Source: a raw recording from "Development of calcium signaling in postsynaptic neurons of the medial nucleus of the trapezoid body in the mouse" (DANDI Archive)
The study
The MNTB is an auditory brainstem relay of glycinergic neurons, each driven by a giant glutamatergic synapse, the calyx of Held. The authors image calcium in slices from mice aged one day to three weeks, spanning hearing onset (about day 12), while giving receptor agonists or trains of electrical stimuli.

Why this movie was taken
It is one of many recordings made to compare calcium signalling across ages and receptors. Here AMPA, an agonist of AMPA-type glutamate receptors, was applied to a slice from a postnatal day 21 mouse (sex unknown). Left: widefield GCaMP fluorescence (brighter when calcium rises), not corrected for bleaching. Right: change from the first 40 s, roughly corrected for bleaching; dark grey is none, black -7.3%, white +22%. The clip runs 0 to 595 s in 100 frames, about 6 s apart (every second raw frame, pixels binned 4x4). Application time, dose and spatial scale are not recorded. Motion is uncorrected: paired light and dark edges on the right suggest tissue movement, slowly darkening cells may be bleaching, and bands or uniform shifts may be optical.

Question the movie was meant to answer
Does calcium in MNTB cells change during a recording with AMPA at this age, and if so when and in which cells?

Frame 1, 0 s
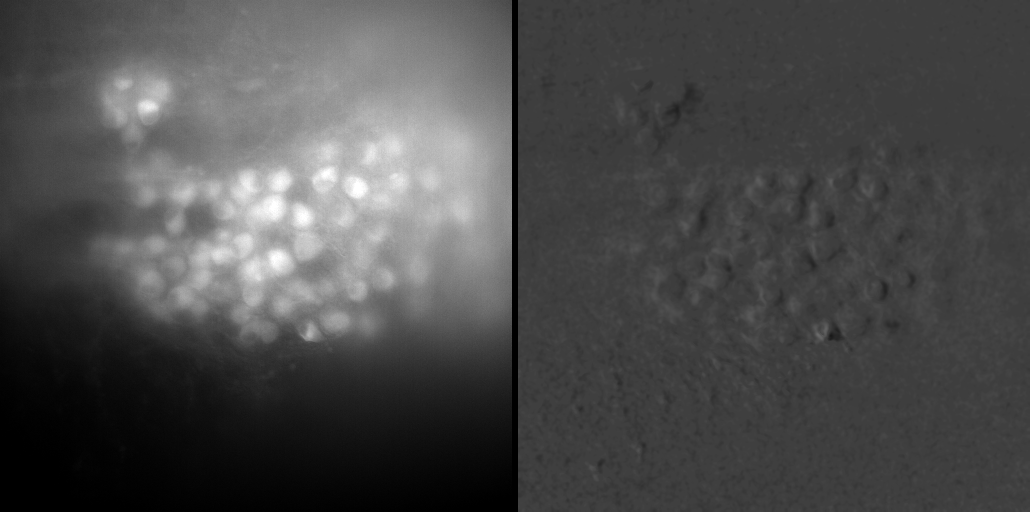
The MNTB principal neurons form a packed field of round, GCaMP-expressing cell bodies, with a smaller cluster set apart from the main group. Each is a glycinergic relay cell that normally receives one calyx of Held, whose glutamate opens AMPA receptors and drives precisely timed spikes, so that the cell delivers fast inhibition to other auditory nuclei. Bath AMPA bypasses the calyx and acts on the receptors directly. Calcium could then enter through voltage-gated channels opened by depolarization, and through AMPA receptors that lack GluA2, while pumps, exchangers, buffers and mitochondria limit the rise. By P21, well after hearing onset, the neurons are known from other work to have fast, GluA4-rich receptors and strong potassium currents, which probably restrain prolonged depolarization. The experiment asks how much calcium signal AMPA still evokes.

For now the neurons appear to be at rest: the change map is almost uniformly flat, and no soma brightens as a whole. The paired light and dark rims on many cells fit a slight tissue shift rather than calcium entry. The neurons differ in raw brightness, but this could reflect GCaMP expression, depth or resting calcium, so it does not identify active cells.

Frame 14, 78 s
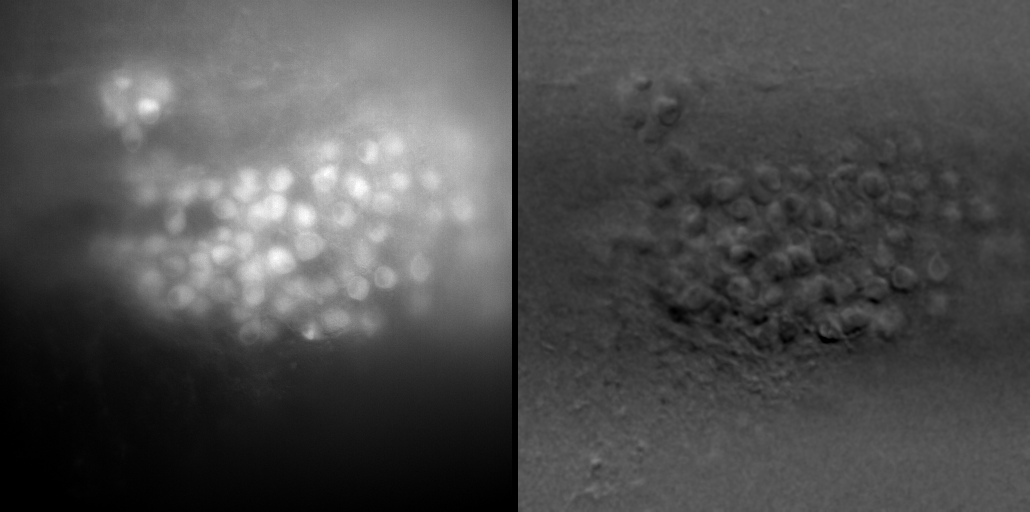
The MNTB neurons still show no clear calcium rise. Instead, the tissue around them begins to move. From about 54 s, and more clearly from 66 s, somata across the main field and the small cluster gain paired light and dark edges or thin rings, while no cell body brightens throughout. In the raw signal, several neurons at the edge of the field away from the small cluster look more sharply outlined, with paler centres, as expected if they come into focus and GCaMP is largely excluded from their nuclei.

The shared onset across the nucleus, including cell-free tissue, fits a small shift and tilt of the slice, perhaps from a change in bath flow. A DHPG slice from the same animal drifts in a similar way, so such movement is not specific to AMPA. Early swelling, as AMPA-driven sodium and chloride entry draws in water, is possible but has no support yet. The broad dark band over the nucleus appears because the tissue above and below lightens in one step at 66 s while the nucleus barely changes, which fits a lamp or camera effect and not falling calcium. A small calcium rise could be hidden beneath this movement.

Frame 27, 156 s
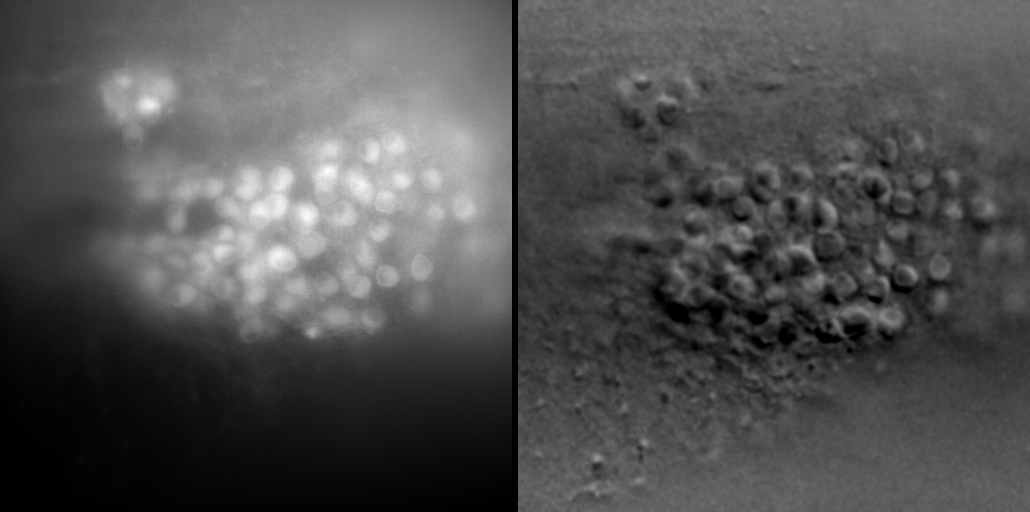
The MNTB neurons still show no convincing calcium rise; the tissue carrying them keeps shifting, then nearly settles. The paired edges strengthen until about 102 s and then largely hold. On many somata the light edge lies on the side away from the nucleus's dark lower border, and fine structures in the cell-free tissue also gain paired edges. This shared direction favours displacement of the slice over swelling of each neuron in place. Swelling of the whole slice is also not supported, because the main field moves toward the small cluster, so the distance between them shrinks slightly (by about 0.5%) when swelling should stretch it.

A few neurons at the end of the nucleus far from the small cluster look lighter across much of their bodies. They also look sharper in the raw signal, so a focus change could explain this as well as calcium entry.

If AMPA has arrived, receptor desensitization, potassium currents and calcium clearance may be keeping the response small. It may equally not have reached these cells, and the movement could mask a modest rise.

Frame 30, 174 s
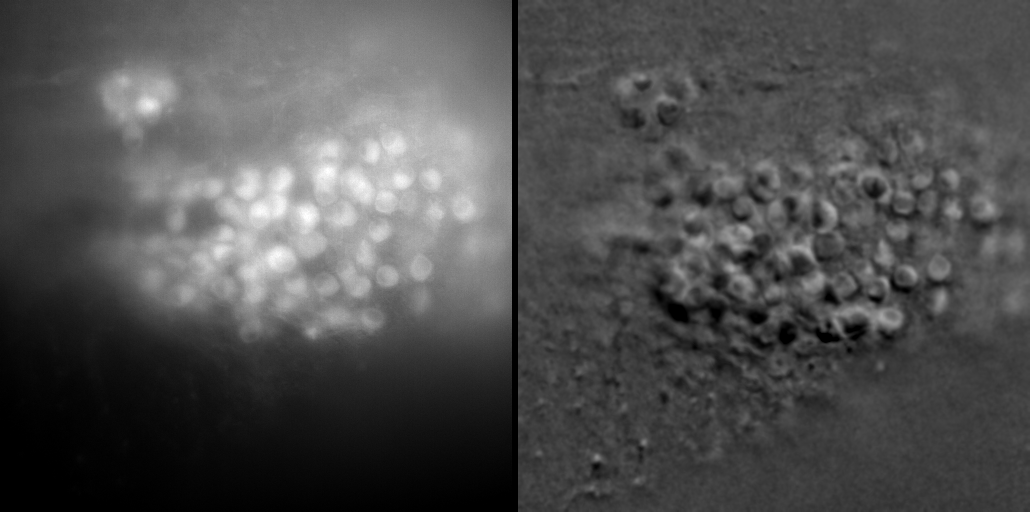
The MNTB neurons show no cell-by-cell calcium response, but the nucleus as a whole begins to brighten slightly. From about 162 s its signal climbs by roughly 1.5%, and the tissue beyond both ends of the nucleus climbs with it, while the paired edges on the somata keep nearly the same pattern. The slice has therefore almost stopped moving, and movement does not explain the gain. A weak, widespread calcium rise in somata and the dendrites and axons between them would look like this. So would a small change in illumination or bath optics, because the gain is similar in neurons and in the tissue around them.

The broad dark band over the nucleus disappears at 174 s mainly because the tissue above and below it drops back in one step, as it had risen at 66 s; this is optical. Several neurons at the end far from the small cluster stand out slightly more, some across most of the soma, but most were already lighter at 156 s and are in sharper focus. A calcium response would become convincing if particular somata brightened more than their surroundings while their edges stayed fixed.

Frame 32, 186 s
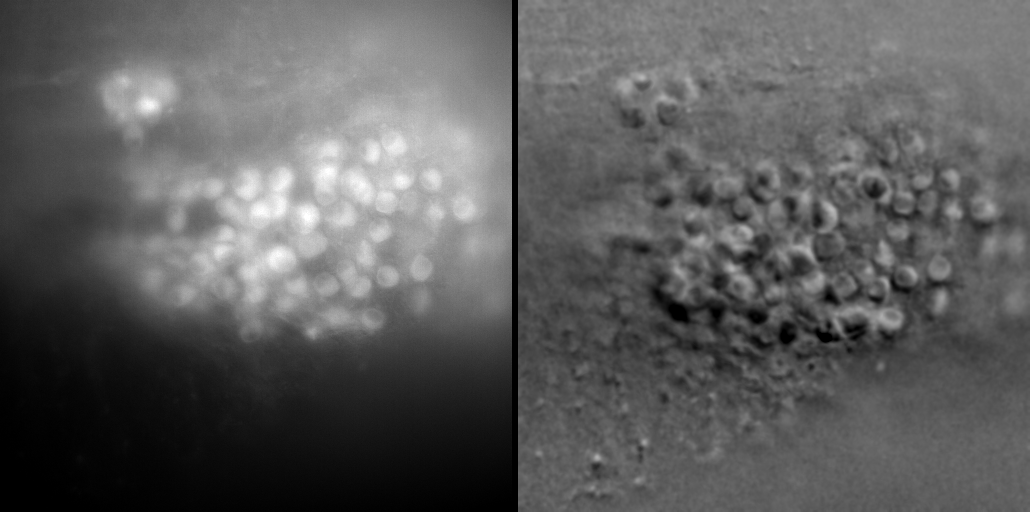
The MNTB neurons still show no calcium response of their own. Between 180 and 186 s the change map lightens abruptly in the tissue above and below the nucleus, by about 4 to 6%, while the nucleus itself gains less than 1%. An AMPA-driven rise should be largest in the GCaMP-filled somata and should not skip them, so a flicker in the lamp or camera that spares the middle of the field is much more likely.

The neurons lose contrast against the paler outer tissue only because of that flicker. Beneath it, the slow, shared brightening of the nucleus that began at about 162 s is levelling off, at roughly 2 to 2.5% in total. It is still too even to tell weak, widespread calcium entry from a change in light. The paired edges on the somata stay fixed, so the slice has not shifted again, and no individual soma gains enough over its neighbours to count as a responder.

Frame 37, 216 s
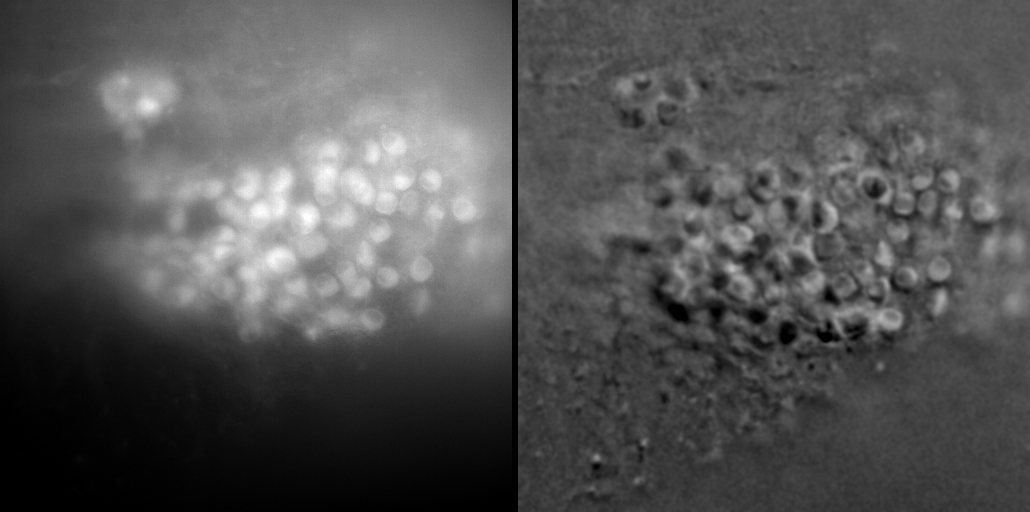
The MNTB neurons still show no calcium response of their own. The lightening of the tissue above and below the nucleus seen at 186 s holds until 210 s and then drops away in one step by 216 s, while the nucleus between them hardly changes. Calcium cleared by pumps, exchangers and mitochondria would decay over several frames and mostly in the labelled cells. This abrupt on-and-off change outside the nucleus instead confirms a lamp or camera flicker.

The nucleus keeps the small, even brightening it reached by about 190 s, without building or fading. If this is calcium, it is a weak and sustained elevation shared by somata and neuropil; a lasting change in light or bath optics explains it equally well.

As the outer tissue darkens, the far-end neurons seem to stand out more, much as at 174 s, but their own signal is steady and the paired edges stay fixed. A lasting focus change explains their lightness most simply.

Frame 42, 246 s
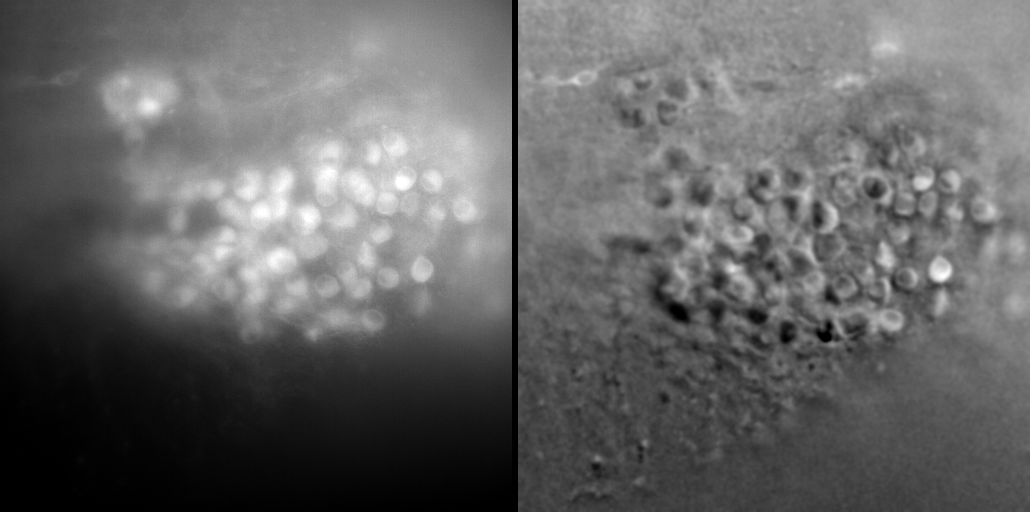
The first convincing calcium rises appear, both in a few cells and in the tissue around them. At the far end, one neuron begins to brighten across its soma by 240 s and is about 9% brighter by 246 s, when a second joins it. Outside the nucleus, near the small cluster, a thin process with a ring-like swelling lights up from 240 s, perhaps a spindle-shaped cell with its neurites, and blurred cell-like patches above the main field brighten too. The paired edges stay fixed, so movement does not explain these changes.

At the same time a diffuse rise begins: the tissue above the nucleus gains roughly 7% and the nucleus about 2.5% by 246 s. It is not even, as a brighter lamp would be. The bright somata of the small cluster barely share it, and the tissue below the nucleus gains little. It therefore probably reports calcium in dendrites, axons, glia or out-of-focus cells, with the strongest signal above the nucleus and beyond its far end.

AMPA reaching the tissue could depolarize these cells and open voltage-gated calcium channels, with calcium-permeable AMPA receptors contributing. Most MNTB somata rise no more than the tissue around them. With the application time unknown, spontaneous activity remains possible.

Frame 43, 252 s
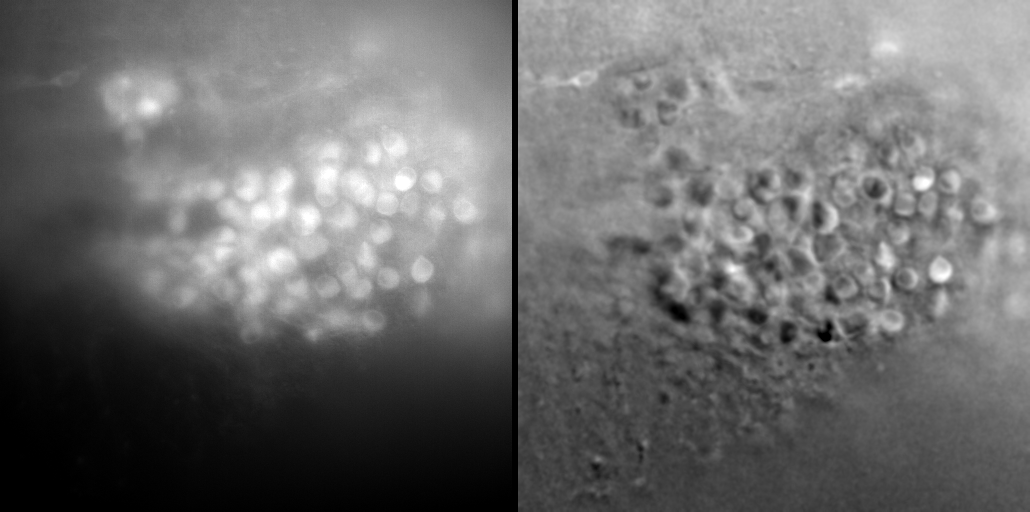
The diffuse calcium rise spreads further while the two responding far-end neurons take different courses. By 252 s the nucleus has gained nearly 4% since 234 s, and the cell-free tissue beyond its far end about 6%, so the neuropil, glia or deeper cells are still filling with calcium faster than they clear it. Most MNTB somata rise only as much as this background, so their own share cannot be separated.

The neuron that brightened first stays high but gains no more, and its centre looks slightly greyer than its rim, whereas the second brightens a little further, mainly in the half of its soma that was already light. For the first, calcium entry and clearance are probably near balance. Part of the second's gain may be the rising background. The uneven brightness within each soma may reflect the GCaMP-poor nucleus and the earlier tissue shift as much as local calcium.

Staying elevated across frames about 6 s apart argues against a single brief transient and fits sustained depolarization or repeated firing, though GCaMP's slow decay lengthens any signal. The process near the small cluster also stays bright.

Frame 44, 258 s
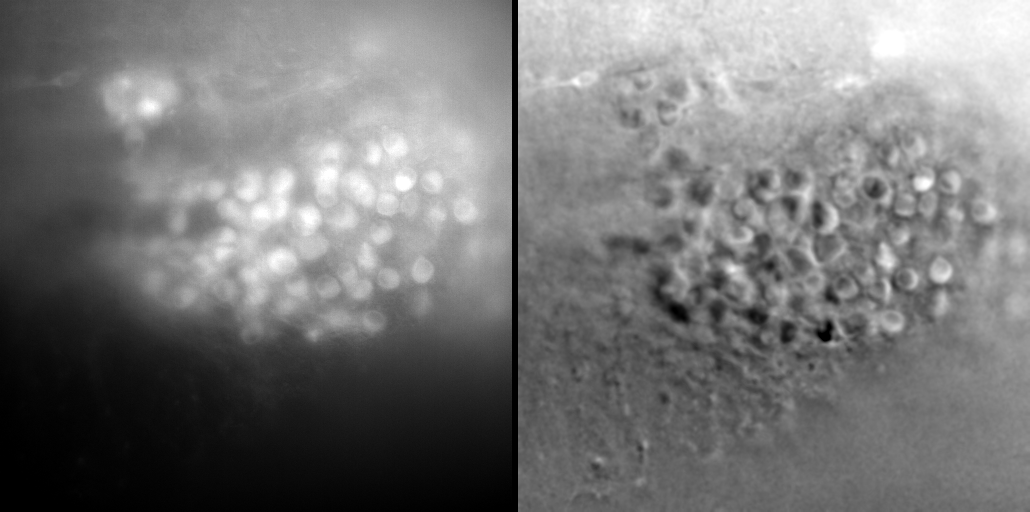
Calcium is now falling in the far-end neuron that responded first: its whole soma dims by about 3%, while the tissue around it only levels off. Clearance by pumps, exchangers and mitochondria probably now exceeds entry, as depolarization or firing wanes through receptor desensitization, potassium currents or calcium-channel inactivation. The second neuron has stopped rising and holds, so the two appear to run through the same sequence out of step. Such staggered timing suits cell-by-cell activity.

The diffuse signal is at its peak: the nucleus and the tissue beyond its ends barely change from 252 to 258 s. Its slower course than the first neuron's suggests a different population, perhaps dendrites, axons or glia, or drug still reaching deeper tissue.

The sharp extra whitening above the nucleus and lightening below it at this step is mostly the flicker seen before, because the nucleus between them does not share it. The blurred patch above the main field whitens with it, so that last gain is largely optical. The process near the small cluster stays bright. No further MNTB neuron clearly stands out.

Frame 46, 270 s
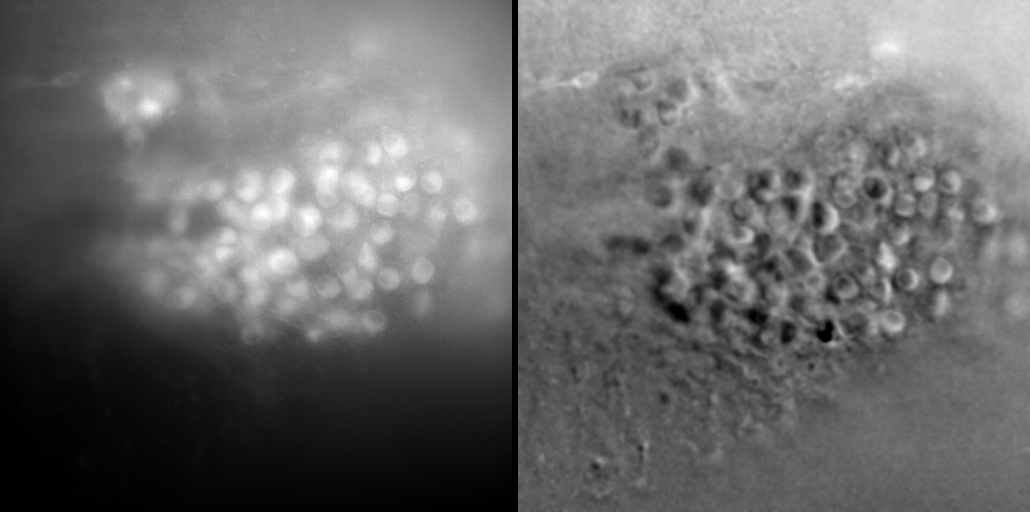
Calcium is now falling in both responding far-end neurons and in the tissue as a whole. The first neuron fades fastest and by about 264 to 270 s stands out no more than it did before the response, giving an event of roughly 20 to 25 s. The second begins to dim at 264 s and clearly at 270 s, when it is still raised. Clearance by pumps, exchangers and mitochondria probably outpaces entry in each, and GCaMP's own decay lengthens the apparent response.

The diffuse signal declines more slowly. By 270 s the nucleus has lost about two thirds of its gain and the tissue beyond the far end about half. A smooth decay over several frames, without movement of the cell edges, suits calcium clearance after a shared response better than the abrupt flickers seen earlier.

The process near the small cluster and the blurred patch above the main field fade at about the pace of the tissue around them, so they show no clearly separate time course. Most MNTB somata follow the background down, and the responses that stand out from it remain sparse and transient.

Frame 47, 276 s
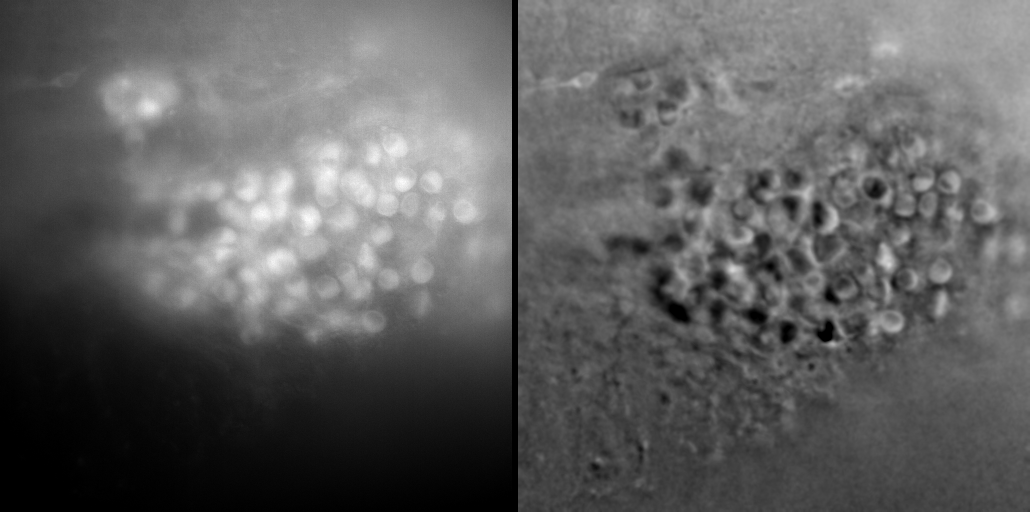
The tissue-wide calcium signal continues to clear, and the two responding far-end neurons have largely lost their own signal. By 276 s the nucleus is back at the brightness it had just before the response, while the tissue above it and beyond the far end is still somewhat raised. The second neuron loses the peak in its brighter half and is nearly back to its earlier level. The first had already rejoined its surroundings, so its further greying is shared with them. Pumps, exchangers and mitochondria could explain the fall, with entry reduced as depolarization or firing wanes. Part of the darkening above and below the nucleus at this step is again the optical flicker.

Many somata also change focus or shift very slightly, and their light and dark edges rearrange, including in neurons that never responded. The near-stillness seen since about 174 s has therefore been interrupted, and redistribution of light within a soma need not be local calcium.

The process near the small cluster remains visible but is dimmer, in step with the tissue around it. No further MNTB neuron shows a convincing rise.

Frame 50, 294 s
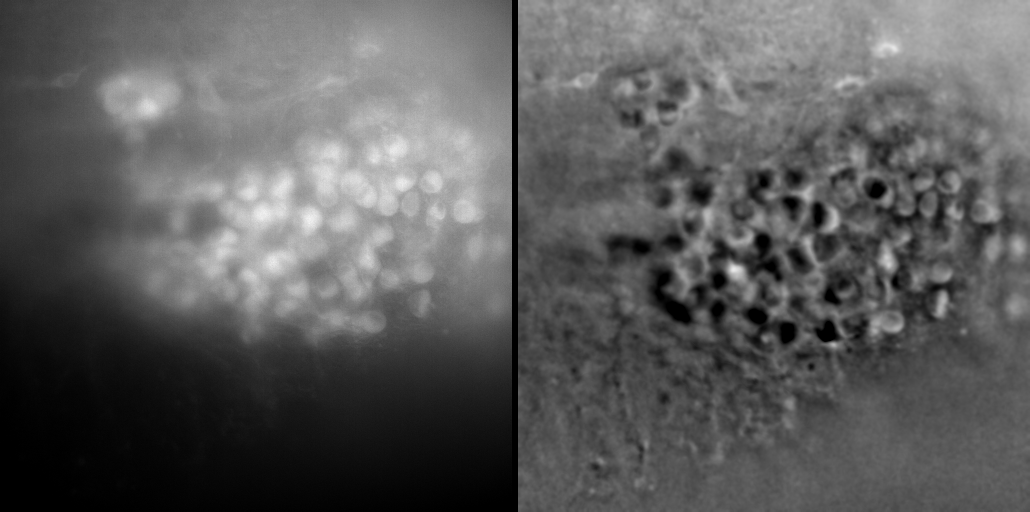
The last of the tissue-wide calcium signal drains away while the slice changes focus, mainly between 276 and 288 s. The tissue beyond the nucleus's ends falls smoothly back to or below its earlier level, as expected from clearance, but the nucleus falls further than it had risen, so focus and bleaching must contribute. The two far-end responders show no raised signal of their own.

Many somata, including ones that never responded, become half light, half dark. Outlines soften in the middle of the nucleus, at its small-cluster end and in the small cluster, while far-end somata become slightly crisper. Opposite focus changes at the two ends fit a tilt of the slice better than calcium falling in all of these neurons at once. The pattern then largely holds to 294 s.

The blurred patch above the main field now has a sharper, ring-like, cell-like outline, so a small cell has come into focus there; its remaining brightness cannot be read as new calcium entry. The swelling near the small cluster fades with its surroundings. Inside the main field, one neuron nearer the small cluster gains slightly as its neighbours dim, but the focus change makes this uncertain.

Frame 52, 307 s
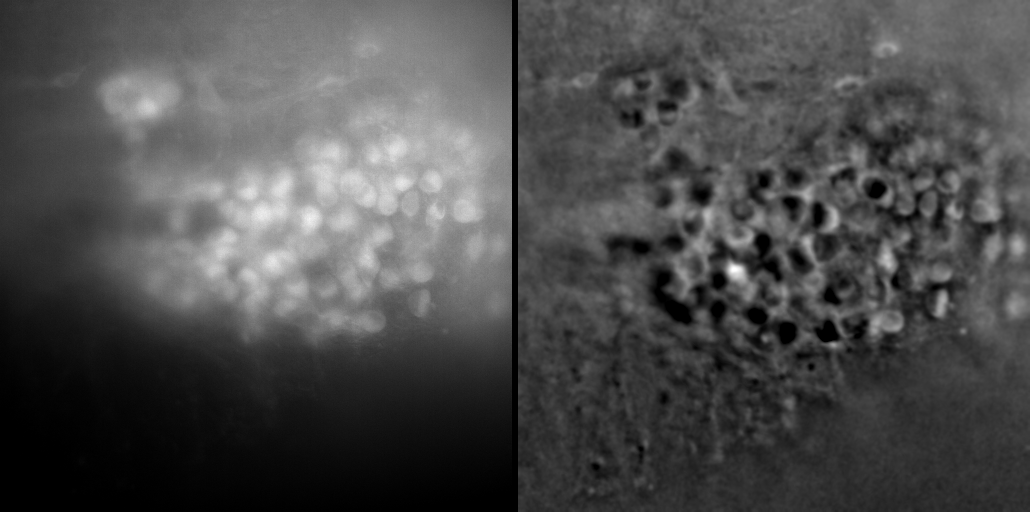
One MNTB neuron, inside the main field toward the end nearer the small cluster, is probably starting a calcium rise. Part of its soma was already light at 294 s, but over the next two frames it becomes whiter and more compact, gaining nearly 3% by 307 s while the rest of the nucleus dims slightly. The edges of neighbouring cells are now almost fixed, and no other soma brightens like it. Local calcium entry is therefore likelier than movement, perhaps through voltage-gated channels opened by AMPA-driven depolarization, though spontaneous firing would look the same. The focus change just before leaves some doubt, so it needs to persist or grow.

The darkening of the tissue above and below the nucleus at 307 s is the familiar optical flicker, which spares this neuron's level of the field. The swelling near the small cluster and the small cell above the main field grey with it, so that step cannot be read as calcium clearance. The far-end responders show no renewed rise. Most other neurons remain without a clear response, so the activity is still sparse.

